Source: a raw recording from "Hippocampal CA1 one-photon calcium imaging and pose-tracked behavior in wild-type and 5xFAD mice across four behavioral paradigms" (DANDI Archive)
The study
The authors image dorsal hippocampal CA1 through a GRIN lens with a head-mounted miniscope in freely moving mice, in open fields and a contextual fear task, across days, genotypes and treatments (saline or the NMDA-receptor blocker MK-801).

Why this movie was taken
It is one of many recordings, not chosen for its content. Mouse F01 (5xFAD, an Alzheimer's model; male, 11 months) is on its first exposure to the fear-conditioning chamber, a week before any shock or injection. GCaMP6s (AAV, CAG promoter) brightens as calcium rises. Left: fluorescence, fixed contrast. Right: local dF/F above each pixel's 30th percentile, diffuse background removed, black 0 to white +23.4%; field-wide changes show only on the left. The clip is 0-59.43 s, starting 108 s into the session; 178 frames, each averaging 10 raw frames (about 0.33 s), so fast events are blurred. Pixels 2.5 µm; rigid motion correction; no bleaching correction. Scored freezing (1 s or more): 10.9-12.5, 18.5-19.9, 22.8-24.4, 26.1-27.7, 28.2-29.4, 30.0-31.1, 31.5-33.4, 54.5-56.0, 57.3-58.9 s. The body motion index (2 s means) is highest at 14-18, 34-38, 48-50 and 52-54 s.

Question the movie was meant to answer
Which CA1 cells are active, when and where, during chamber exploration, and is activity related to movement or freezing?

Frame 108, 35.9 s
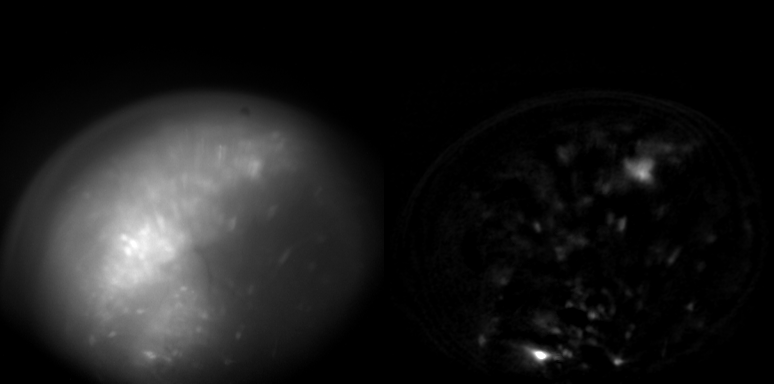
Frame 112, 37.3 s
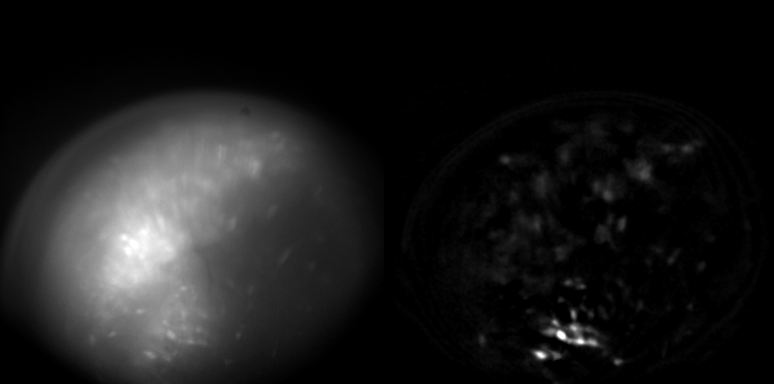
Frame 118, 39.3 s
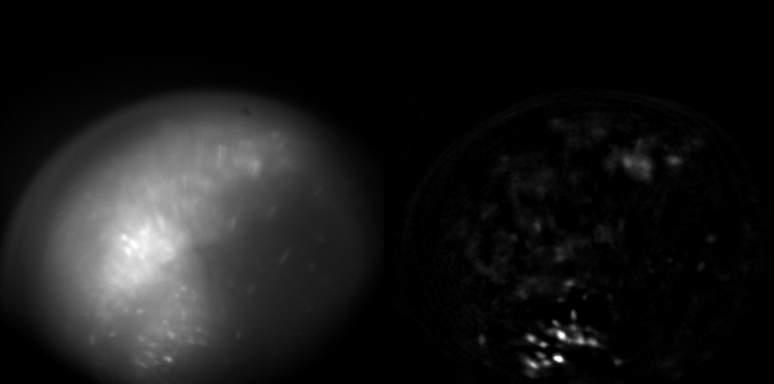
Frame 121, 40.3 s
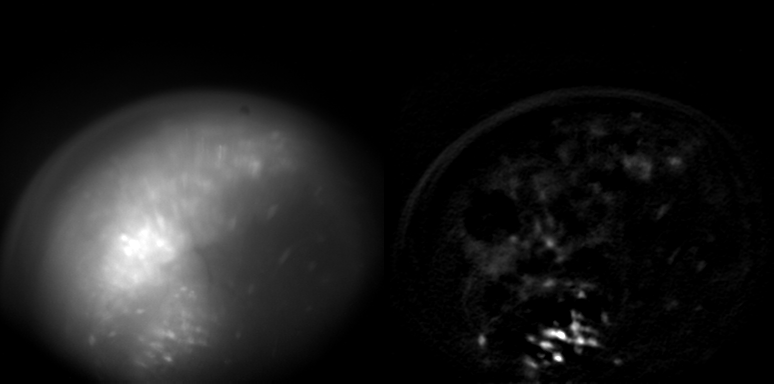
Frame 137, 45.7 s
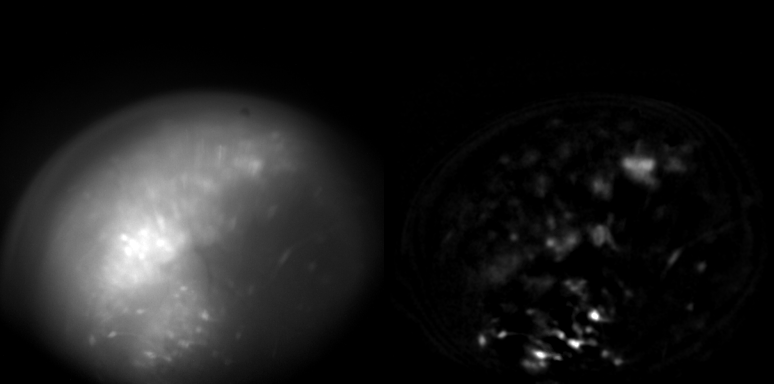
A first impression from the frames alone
One isolated body stays on for about 20 s through movement, ordinary exploration and a freeze. Seen: a body that is not evident at 34.2 s is visible at 35.6-37.3 s. It is then present at the same place in every sampled frame from 38.9 to 57.4 s, and becomes weak by 57.8-58.8 s. Its neighbours turn over many times in that span. The notes do not follow it. Known: GCaMP6s from one burst should fade within a few seconds. Inference: tonic firing (an interneuron, or a neuron with prolonged hyperactivity in this amyloid model), slow glial calcium, or a pyramidal cell in a large field. It begins during vigorous movement, when the tissue can shift, so a body moving into focus is a real alternative. It outlasts the rim signal and fades in the last freeze.

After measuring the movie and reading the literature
One edge cell stays bright for 17 seconds
One cell-sized body at the edge of the field, already faintly visible before, jumps in brightness and keeps a raised contrast for about 17 seconds, longer than one burst plus indicator decay would give, which suggests ongoing neuronal firing, although its cell type is unknown and part of the rise is shared with the surrounding background.

At the outer edge of the imaged CA1 field sits one compact, soma-sized body, apart from the busy cluster. The first reader said it appears at about 35 s, stays on about 20 s and fades in the last freeze. The long elevation is there, in 1 of 68 sources of this clip; the details need correcting.

First, what could not be tested: spikes, cell type, position, plaques, the raw frame rate and the rest of the session. One measurement also speaks against a clean plateau. Its contrast follows the local background (r=0.81), and an additive background regression shrinks the plateau and lets it touch baseline at one point, though that fit is extrapolated.

The body does not appear from nothing. It is faintly visible well before 34 s; the percentile baseline of the dF/F panel hid it. Its contrast is 0.14 at the start, about 0.25 later, 0.20 at 33 s and 0.31 at 39 s, then jumps from 0.33 to 0.45 in 0.67 s. It stays above half-maximum for 17.1 s, with peaks at 41.6, 47.0 and 53.7 s, and is still raised when the clip ends. It is the longest run in the clip at three thresholds.

Drift into focus is unlikely for the plateau: total light doubles, a fixed body nearby stays flat, neighbours keep their widths, and a brief tissue shift at the step has passed while the cell stays bright. The 34-40 s ramp is unresolved: it begins in movement, and a neighbour dims as the body brightens.

One burst followed by slow decay is not enough. Deconvolved input at 43-52 s exceeds that of simulated single bursts at least fifteenfold for decay times of 2-8 s. I infer ongoing or repeated firing of a neuron, about 65%. Interneuron and pyramidal cell cannot be separated; glia are unlikely given the sub-second step. Movement coupling is not significant (p=0.067), and the decline begins before the freeze.

Runs of 15 s or more occur in 12 of 301 sources in 4 of 5 other movies, but no wild-type example is clean, so genotype is open. A body that is probably the same one is bright throughout a clip two weeks later; tonic firing and excess indicator both fit.

The record says nothing about it and no paper was found. The nearest work opened reports prolonged calcium in amyloid cortex. What remains is one ordinary example, and a warning that percentile baselines can make a visible cell seem to appear.

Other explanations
1. Shared background/neuropil: about 15% as the main cause of the long elevation, and probably part of the slow component. For: contrast correlates with background, r=0.81; regression shrinks the plateau. Against: the 40.3 s step and 53.7 s peak have no match in the annulus.
2. Focus or axial shift: about 5% for the plateau; unresolved for the 34-40 s ramp. For: ramp begins in movement, the body's fit narrows (sy 4.5 to 3.7 px), the neighbour (112,334) loses a third of its flux (980 to 637) while the body gains 60%, and the tissue moves briefly at the step. Against: flux, neighbour widths, flat fixed body.
3. One burst with slow decay: about 3%. A few bursts summed remain possible and count as repeated firing: at tau 8 s, 8 events leave an rms of 0.014, twice the noise.
4. Glia: about 8%. The 0.67 s step and soma-like shape argue against; CAG is not neuron-specific and no marker exists.
5. Indicator-rich or unhealthy cell: about 15%, overlapping with the main reading. High persistent brightness in S3 fits this as well as tonic firing does.
6. Interneuron or pyramidal cell with a large field: not separable; no position data or marker.
7. Amyloid-related hyperactivity: neither supported nor excluded (two wild-type movies, no clean sustained case in them, no plaque image).

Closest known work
Nearest: PMC13613365 (opened, passages read), review of calcium imaging in Alzheimer's mice. Lists prolonged dendritic transients in APP/PS1 cortex (Bai 2017) and persistent calcium overload in about 20% of neurites (Kuchibhotla 2008). Same: long calcium elevation in amyloid mice. Differs: cortex, dendrites or neurites. Left as new: only one soma-like CA1 example, without a mechanism.
PMC12405281 (opened, passages): one-photon CA1 imaging in 5xFAD fear conditioning; network burst rates and durations, no single-cell sustained elevation in the passages seen.
PMC6428725 (opened, passages): oriens/alveus interneurons; somatic calcium and basal fluorescence compared between locomotion and immobility. Same: state-dependent calcium level in CA1 cells. Differs: two-photon, identified interneurons, wild type, treadmill.
PMC8775446 (opened, passages): CA1 miniscope events fitted as fast rise and slow decay, overlapping events subtracted in turn. Summed events are thus expected.
PMC8060029 and PMC11592077 (opened, passages): indicator decay only.
PMC6861217 (abstract only): long plateau potentials in OLM interneurons; a lead.
PMC11265795 (abstract only): aberrant hippocampal calcium after synapsin-AAV indicator; a lead for rival 5.

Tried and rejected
Could not be run: full-frame-rate raw trace, rest of the session, spikes, cell-type marker, the animal's position, plaques.
Movement coupling: Spearman rho 0.50 in S1 but circular-shift p=0.067, and 0.07 in the S3 match; not claimed. Freezing: 0.268 in freezes against 0.290 outside, confounded with clock time. Sharpness: correlates at -0.31, the wrong sign for coming into focus. Duplicate frames: none. Clipping: left-panel core 58-92 of 255.
Withdrawn from the first draft: the claim that the effect is not special to amyloid mice (wild-type cases are not clean), and the fraction of frames with input (no control; replaced by the simulation).
Weak points: several neighbour/static fits failed; S1-S3 match rests on a local patch shift of about (-3,+7) px, correlation 0.57, with neighbours displaced (0,+4) and (-3,+6) and the body (-6,+7).
Processing: 10-frame averaging blurs single spikes but should not create a rise lasting 17 s; it prevents separating tonic firing from fast repeated bursts (reasoned, not tested on raw data). The percentile baseline did create the apparent absence at 34 s. The 60 s excerpt cuts off the decline and leaves the true resting level unknown.

